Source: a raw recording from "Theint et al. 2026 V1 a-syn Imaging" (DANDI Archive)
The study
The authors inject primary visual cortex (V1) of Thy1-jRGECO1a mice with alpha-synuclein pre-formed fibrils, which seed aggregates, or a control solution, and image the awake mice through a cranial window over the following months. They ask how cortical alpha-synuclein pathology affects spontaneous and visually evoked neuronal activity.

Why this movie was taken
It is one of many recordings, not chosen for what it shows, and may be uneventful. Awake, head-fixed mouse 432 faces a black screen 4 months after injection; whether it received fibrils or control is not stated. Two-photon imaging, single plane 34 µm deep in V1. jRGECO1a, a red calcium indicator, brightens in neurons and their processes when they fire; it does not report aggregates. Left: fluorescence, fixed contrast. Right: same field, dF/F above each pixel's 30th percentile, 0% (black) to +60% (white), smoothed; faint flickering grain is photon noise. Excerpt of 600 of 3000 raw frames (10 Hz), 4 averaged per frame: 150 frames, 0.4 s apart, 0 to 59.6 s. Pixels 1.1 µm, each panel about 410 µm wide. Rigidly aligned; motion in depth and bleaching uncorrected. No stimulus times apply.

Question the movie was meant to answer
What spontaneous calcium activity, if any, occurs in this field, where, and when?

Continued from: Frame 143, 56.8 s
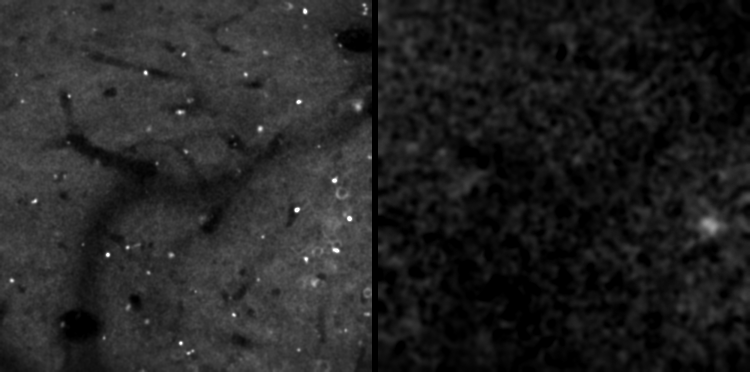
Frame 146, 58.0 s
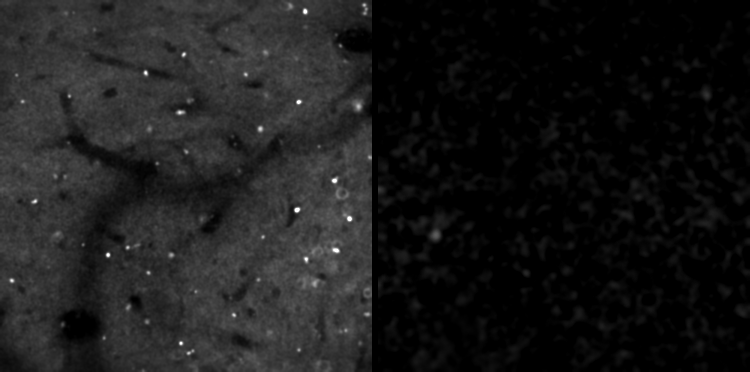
The local flare near the first cell dies away, and the cluster returns to silence. The compact spot loses about half its dF/F by 57.2 s, stays faint in almost the same place through 57.6 s and is gone by 58.0 s. That tail outlasts the indicator's own decay, so it fits a dendritic or somatic event with some continued calcium entry, while the surrounding neuropil falls from about 6% to 2% over the same time. A weak spot far beyond the vessel trunk at 57.2 s, at the site active near 50 s, lasts one frame and could be a short process or cell.

At 58.0 s dF/F is near its lowest across the field. The first cell's ring is clear yet shows no dF/F rise, so a visible ring alone does not mimic its firing. A small spot across the trunk does brighten: it is the far cell active near 43.6 and 46.4 s, now firing weakly while everything else is quiet, so its activity need not follow the neuropil.

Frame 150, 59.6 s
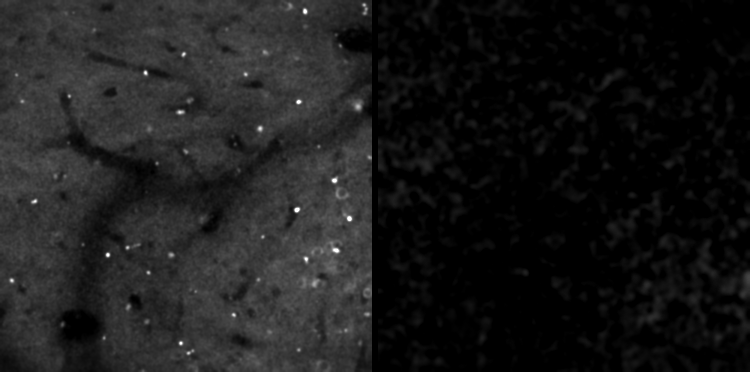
The last activity in this excerpt is weak and local. The far cell beyond the vessel trunk holds its faint rise through 58.4 and 58.8 s and is gone by 59.2 s, consistent with slight continued firing followed by calcium clearance. At 58.8 s a site at the field's edge, just above the ring-shaped cell cut by the edge, flares within one frame; it is the site that lit up with the first cell at 47.6 s. It loses most of its dF/F by 59.2 s, but a weak glow at 59.6 s suggests a few more spikes.

The neuropil around the cluster lifts slightly from 58.8 s and remains faint at 59.6 s, well below the earlier flares, perhaps from shared input. The first cell stays quiet, so this edge site can be active without it.

Over the minute, individual cells fired intermittently and often staggered, neuropil patches recurred around the cluster, and several brief lifts involved the whole field. This recording alone cannot link that pattern to fibrils or control solution.

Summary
The plane samples layer 1 of visual cortex, where dendrites and axons surround a few cell bodies. When neurons spike or dendrites open calcium channels, jRGECO1a brightens, then fades as calcium is cleared.

The first ring-shaped cell fired at 5.6 s, and others in its cluster followed, staggered, until 7.2 s. An edge cell fired twice between 15.6 and 17.6 s and for over a second from 40.0 s. The first cell fired repeatedly, most clearly at 21.6, 23.6, 29.6, 37.6, 40.4 and 48.4 s and, most strongly of all, at 54.4 s, when processes around it lit up too. A low cluster cell fired at 36.8 and 49.6 s, a close neighbour at 44.4 s, and a probable cell beyond the vessel trunk at 18.0, 43.6, 46.4 and 58.0 s.

Neuropil around the cluster flared at 29.6 s, rose weakly at 34.4 s and built from 38.8 to 40.0 s, then activity reached the far side of the trunk about a second later. Brief field-wide lifts of 8 to 12% came at 19.6 to 20.0, 40.4 to 41.6 and 43.6 s. Bright puncta did not change with them, so they are probably neuropil calcium rather than depth motion. Only weak local activity remained at 59.6 s.

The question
Largely answered for this minute. Spontaneous activity is clear as intermittent transients in several ring-shaped cells, mostly in the cluster on one side of the vessel trunk: the first cell at 5.6, 21.6, 23.6, 29.6, 37.6, 40.4, 46.0, 47.6, 48.4 and 54.4 s, with weaker rises at 10.4 and 28.0 s; the edge cell at 6.8, 15.6, 17.6, 28.8, 40.0 to 41.2 and 56.0 s; a separate edge site at 29.6, 43.6 and 46.4 s; and the low cell at 36.8 and 49.6 s. Other cells fired once or twice, as near 6, 22.4, 44.4 and 44.8 s. Cluster neuropil at 29.6 and 38.8 to 40.0 s is local and real. The field-wide lifts are probably real too: neuropil brightened while steady puncta did not, blood-filled vessels stayed dark, and sideways movement stayed near or below half a micrometre. Some contribution from small depth shifts cannot be excluded. One minute at 34 µm gives no reliable rate and shows no effect of fibrils.

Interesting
1. Cluster neuropil rose from 38.8 s, before the first cell peaked at 40.4 s; yet its largest burst, at 54.4 s, came from a quiet field. Over the minute the cell and nearby neuropil co-vary (r about 0.5 at zero lag), with no consistent lead at 0.4 s resolution. Local input may be one route to firing, among others. Confidence is low. Event-triggered averages over all 3000 frames at full rate, against time-shuffled data, would test it.

2. Ring-shaped cells fire in layer 1, whose neurons are described as GABAergic (PMC10690867), although Thy1-jRGECO1a expression is mainly in pyramidal neurons (PMC6181368). They could be labelled interneurons or displaced excitatory cells. Their activity is fairly certain, their identity unknown. Matching them to post-hoc GABA or GAD67 staining would decide.

3. Bright puncta stay nearly constant while neighbouring cells fire. They may be indicator trapped in lysosomes, as reported in these mouse lines (PMC6181368), or autofluorescent lipofuscin. Confidence is fairly high that they do not report firing, lower on their identity. LAMP1 staining, emission spectra and indicator-negative littermates would separate these; phospho-synuclein staining would test any link to pathology.

